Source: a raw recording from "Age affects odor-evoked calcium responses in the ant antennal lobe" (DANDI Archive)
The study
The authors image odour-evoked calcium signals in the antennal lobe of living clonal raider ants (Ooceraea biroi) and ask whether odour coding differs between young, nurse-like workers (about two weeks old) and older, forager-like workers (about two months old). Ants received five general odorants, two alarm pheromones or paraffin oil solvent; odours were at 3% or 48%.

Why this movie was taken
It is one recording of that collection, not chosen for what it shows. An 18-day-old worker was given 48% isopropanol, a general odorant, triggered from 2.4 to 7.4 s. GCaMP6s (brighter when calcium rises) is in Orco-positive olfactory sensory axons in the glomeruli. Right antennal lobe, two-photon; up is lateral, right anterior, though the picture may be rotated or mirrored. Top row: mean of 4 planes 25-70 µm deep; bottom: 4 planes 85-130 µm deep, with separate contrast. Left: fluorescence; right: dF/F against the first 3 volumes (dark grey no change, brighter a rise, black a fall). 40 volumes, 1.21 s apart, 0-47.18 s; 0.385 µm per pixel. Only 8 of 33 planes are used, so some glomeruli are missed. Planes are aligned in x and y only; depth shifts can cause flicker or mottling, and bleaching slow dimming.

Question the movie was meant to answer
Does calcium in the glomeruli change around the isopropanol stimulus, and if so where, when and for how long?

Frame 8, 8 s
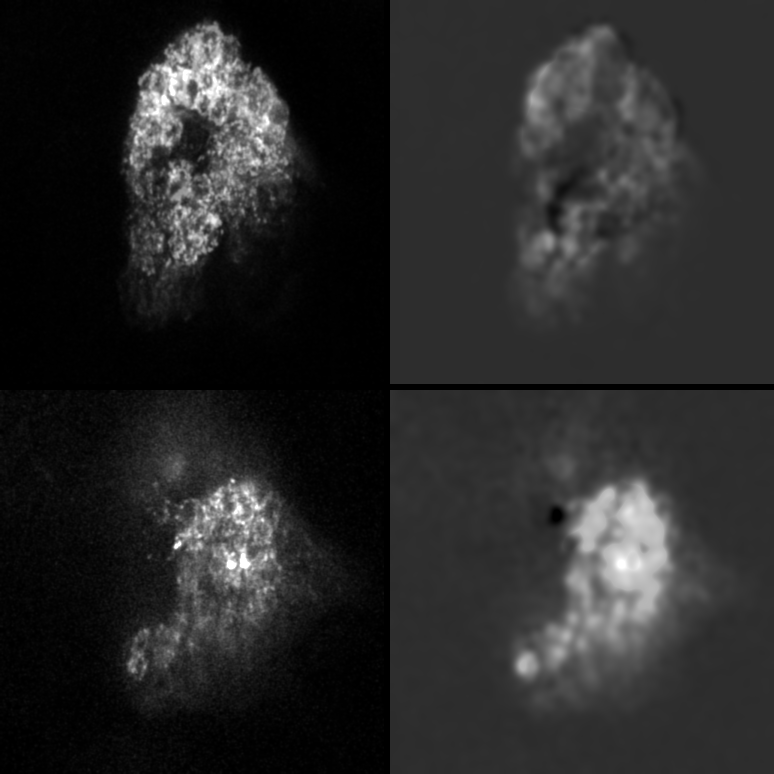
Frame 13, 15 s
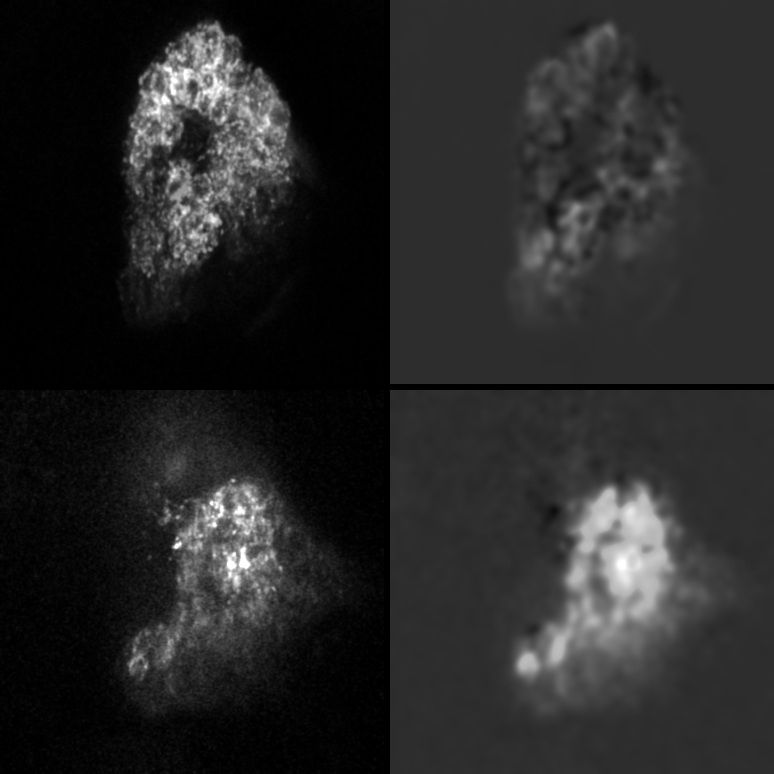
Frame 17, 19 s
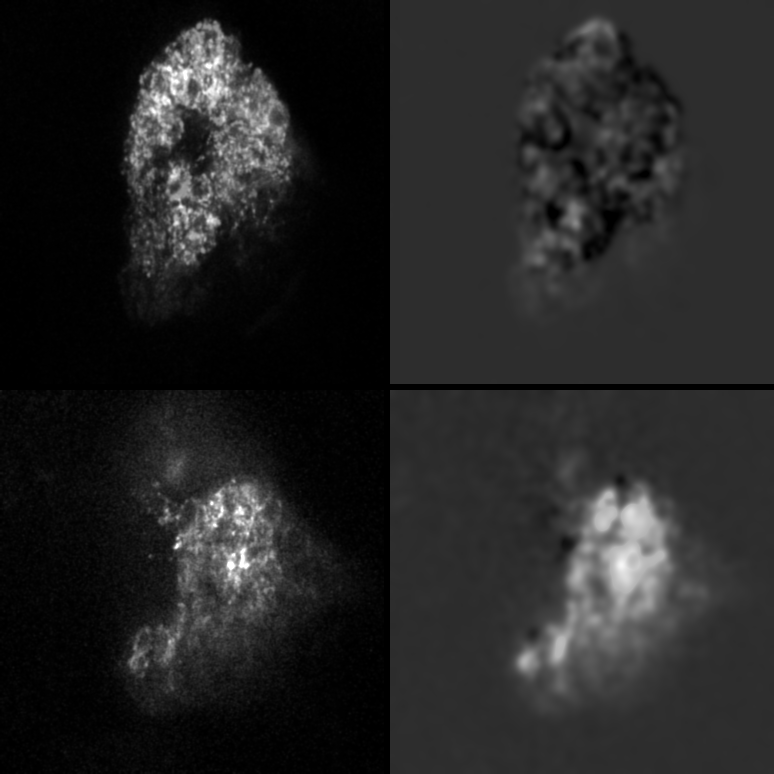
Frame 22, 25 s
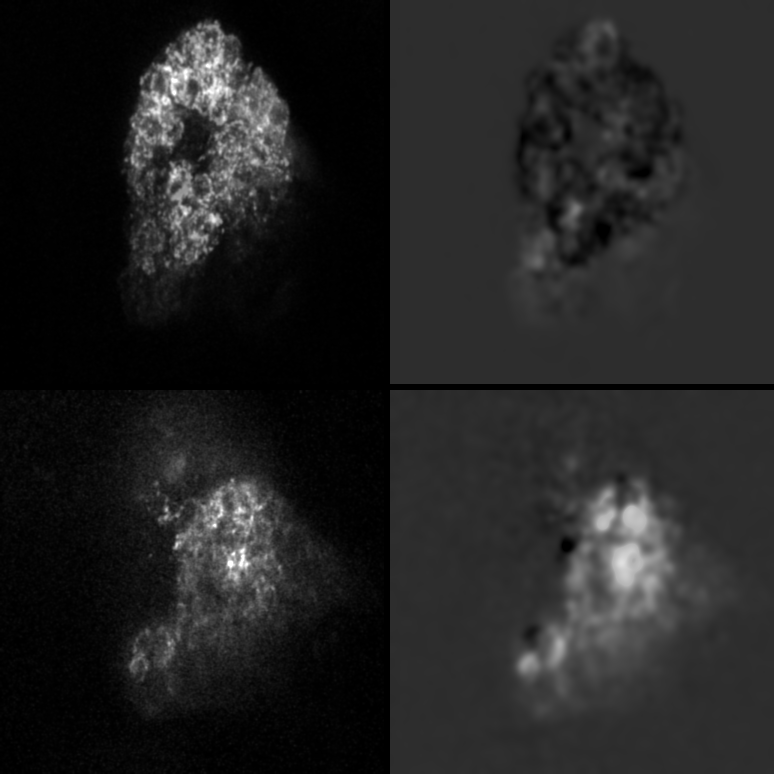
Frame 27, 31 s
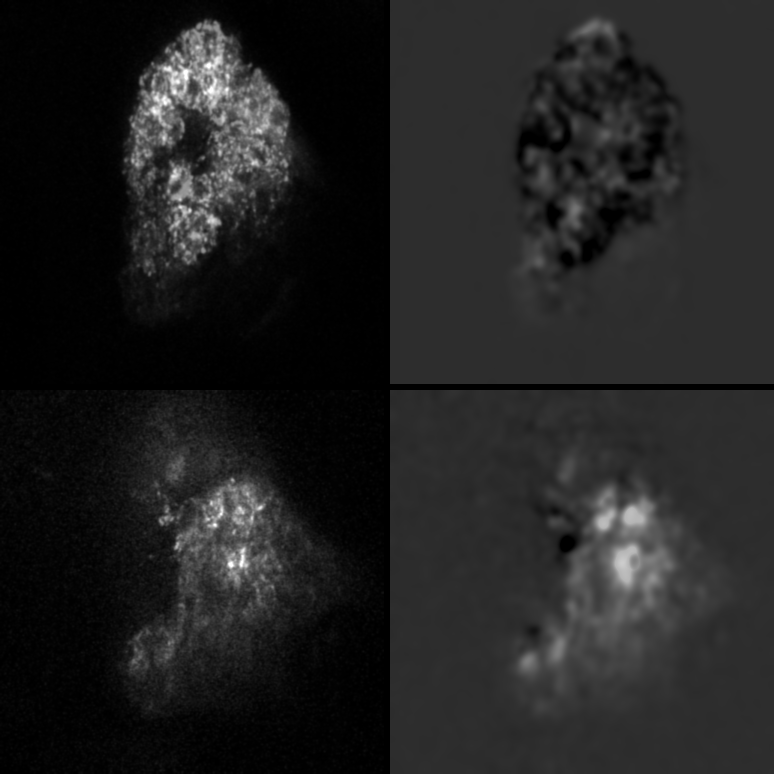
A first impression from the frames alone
Deep and shallow sensory terminals turn off at different speeds after the same odour pulse. The shallow dF/F peaks near 20% by about 7-8 s and is back at its starting level by about 17-19 s. The deep dF/F stays near its peak until about 13 s and is still about 35% above baseline at 31 s. Odour lingering equally on the whole antenna would be expected to hold both up. The mismatch therefore points to something specific to receptor channel or glomerulus, such as receptor affinity, adaptation, presynaptic inhibition or calcium clearance. Higher affinity in the deep channels could also let falling residual odour drive them longer. Bleaching shortens the apparent shallow response, but a final shallow loss of about 13% by 47 s seems too small and too late to explain the whole difference by 17 s. The mechanism is inference.

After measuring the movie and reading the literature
Bright shallow glomeruli respond faster, fade somewhat sooner
After one strong puff of rubbing alcohol, smell-nerve endings in the upper part of an ant's smell centre fade somewhat sooner than those in the lower part in four of four recordings, but bleaching exaggerates the gap and depth cannot be separated from brightness or response strength.

Two tests the claim needs could not be run: solvent trials for bleaching, and registration of all 33 planes with segmented glomeruli. One that could be run, amplitude matching, came out against a depth effect in the main movie.

The raw curves are as the first reader described. The shallow mean peaks at +21% at 7.3 s and is near zero by 17-21 s; the deep mean holds at 110-120% until about 16 s and is +44% at 30 s. The dismissal of bleaching is wrong. The final shallow -13% is net of any remaining response; a pheromone trial in the same ant, with no bulk response, loses 13-14% by 19-21 s and 21% by 47 s. If bleaching was alike, shallow is still at 56% of peak at 18-21 s, against 83% in deep, and the two are equal by 30-33 s. The apparent switch-off by 17 s is therefore largely bleaching on a small signal.

A smaller difference remains. In 4 of 4 isopropanol trials from 3 ants, corrected shallow is below deep at 18-21 s and falls to 75% of peak sooner. Shallow bleaching would need to be 1.6-2.7 times the control to erase it. Shallow also rises sooner in 4 of 4 raw and 3 of 4 corrected lobe means, which bleaching does not explain. At matched deep signal, shallow is higher on the rise than on the fall in all 58 evaluable, non-independent comparisons; this excludes a fixed reporter nonlinearity on one calcium curve. Depth shift is present, but the steadiest shallow recording, ant C, shows the difference too.

Projection and excerpting matter. Each half is a mean of four planes, 8 of 33 planes are used, and tiles mix glomeruli. Averaging could merge excited with inhibited glomeruli and shorten the shallow mean. Deep tissue is also dimmer and more strongly modulated, with almost no overlap in brightness. Where amplitudes overlap, main shows no difference (late 0.51 and 0.56; n=4 and 2 tiles) and ant C does (0.23 and 0.47; n=5 and 5).

The best reading is that different glomerular populations were sampled. Seen: two response shapes. Inferred: glomerular identity. Untested: adaptation, presynaptic inhibition, calcium accumulation, lingering odour. Simple higher affinity in deep channels is disfavoured because deep rises late.

The source plots isopropanol curves for six glomeruli but its text makes no such comparison. Phasic and prolonged glomeruli are known in ant projection neurons and fly sensory axons. What is left is a new case of a known kind in 3 young ants with one odour, and a warning to correct bleaching before reading offsets.

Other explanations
1. Differential bleaching alone, about 0.15. For: the correction halves the main effect; the bleaching needed in main if shallow copied deep (0.88 at 13 s, 0.83 at 19 s) is within 3-4 points of the control (0.91, 0.87); ants B and C are similarly close. Control tiles vary widely, and trial end points differ (-13% and -3% in one ant). Against: needed curve exceeds 1 at 5 s in 4/4 (1.02-1.07) and the second trial needs 0.69 at 19 s but 0.85 at 47 s. Missing test: paraffin-oil trials.
2. Amplitude or baseline-brightness effect, not depth or class, about 0.15. For: the main-movie match above. A fixed reporter nonlinearity on one shared calcium curve is excluded by the loop test; amplitude-dependent clearance or reporter kinetics are not.
3. Depth shift as main cause, about 0.05. Fine-structure correlation with baseline falls to 0.73 in main shallow and to 0.6 in main deep; ant C shallow is stable (0.88-0.99) and shows the effect. Missing test: full 33-plane depth registration.
4. Lingering odour probably lengthens the deep response, which peaks 1-8 s after odour off, but by itself does not give two shapes. No photoionisation record.
5. Pooling many glomeruli, some inhibited below spontaneous level, about 0.1. Four-plane means and 24-pixel tiles mix glomeruli; segmentation not done.

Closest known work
PMC2841603 (opened), nearest: Camponotus fellah ant; glomerular time courses range from phasic to prolonged tonic or peaking after odour offset. Same: durations differ between glomeruli in an ant. Differs: projection neurons, 1 s pulse, wide-field dye imaging, no shallow/deep comparison in the passages read.
PMC5960692 (opened): Drosophila OSN axons; on, off and prolonged glomerular GCaMP responses. Same cell compartment; differs in species and odours.
PMC4994068 (opened): Drosophila OSN terminals; presynaptic GABA receptors sharpen sustained responses; calcium accumulation suggested at high intensity. Candidate mechanism only.
PMC5418552 (opened): cockroach; two glomerular groups feed on-phasic and temporally varied projection neurons. Similar segregation, but output neurons.
PMC4735300 (opened): odour-specific prolonged receptor responses in Drosophila. PMC3499765 (opened): OSN dynamics depend on receptor family. PMC3226658 (opened): slow store-dependent calcium component after 5 s odour in OSN terminals.
PMC11265976 (opened): source.
Left as new: only the shallow/deep arrangement in Ooceraea biroi OSN terminals, for one odour in 3 ants.

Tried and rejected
Raw peak-normalised decay rejected as a measure because of bleaching. Correlations of late ratio with amplitude or F0 within a plane group were weak or inconsistent (rho -0.30 to 0.67), so neither confound is established as the cause. Tile-by-tile control bleaching was not applied: the control's fine structure matches only moderately (r 0.69 and 0.56), and the control trial may contain slight odour-evoked inhibition. Fall-to-50% is not usable in the corrected second trial because shallow never falls that far; in main it is 23.0 vs 35.1 s with the same-ant control but never reached in shallow with ant D's curve. A script failed and was rerun. The authors' earlier imaging paper was not returned by search and not read.

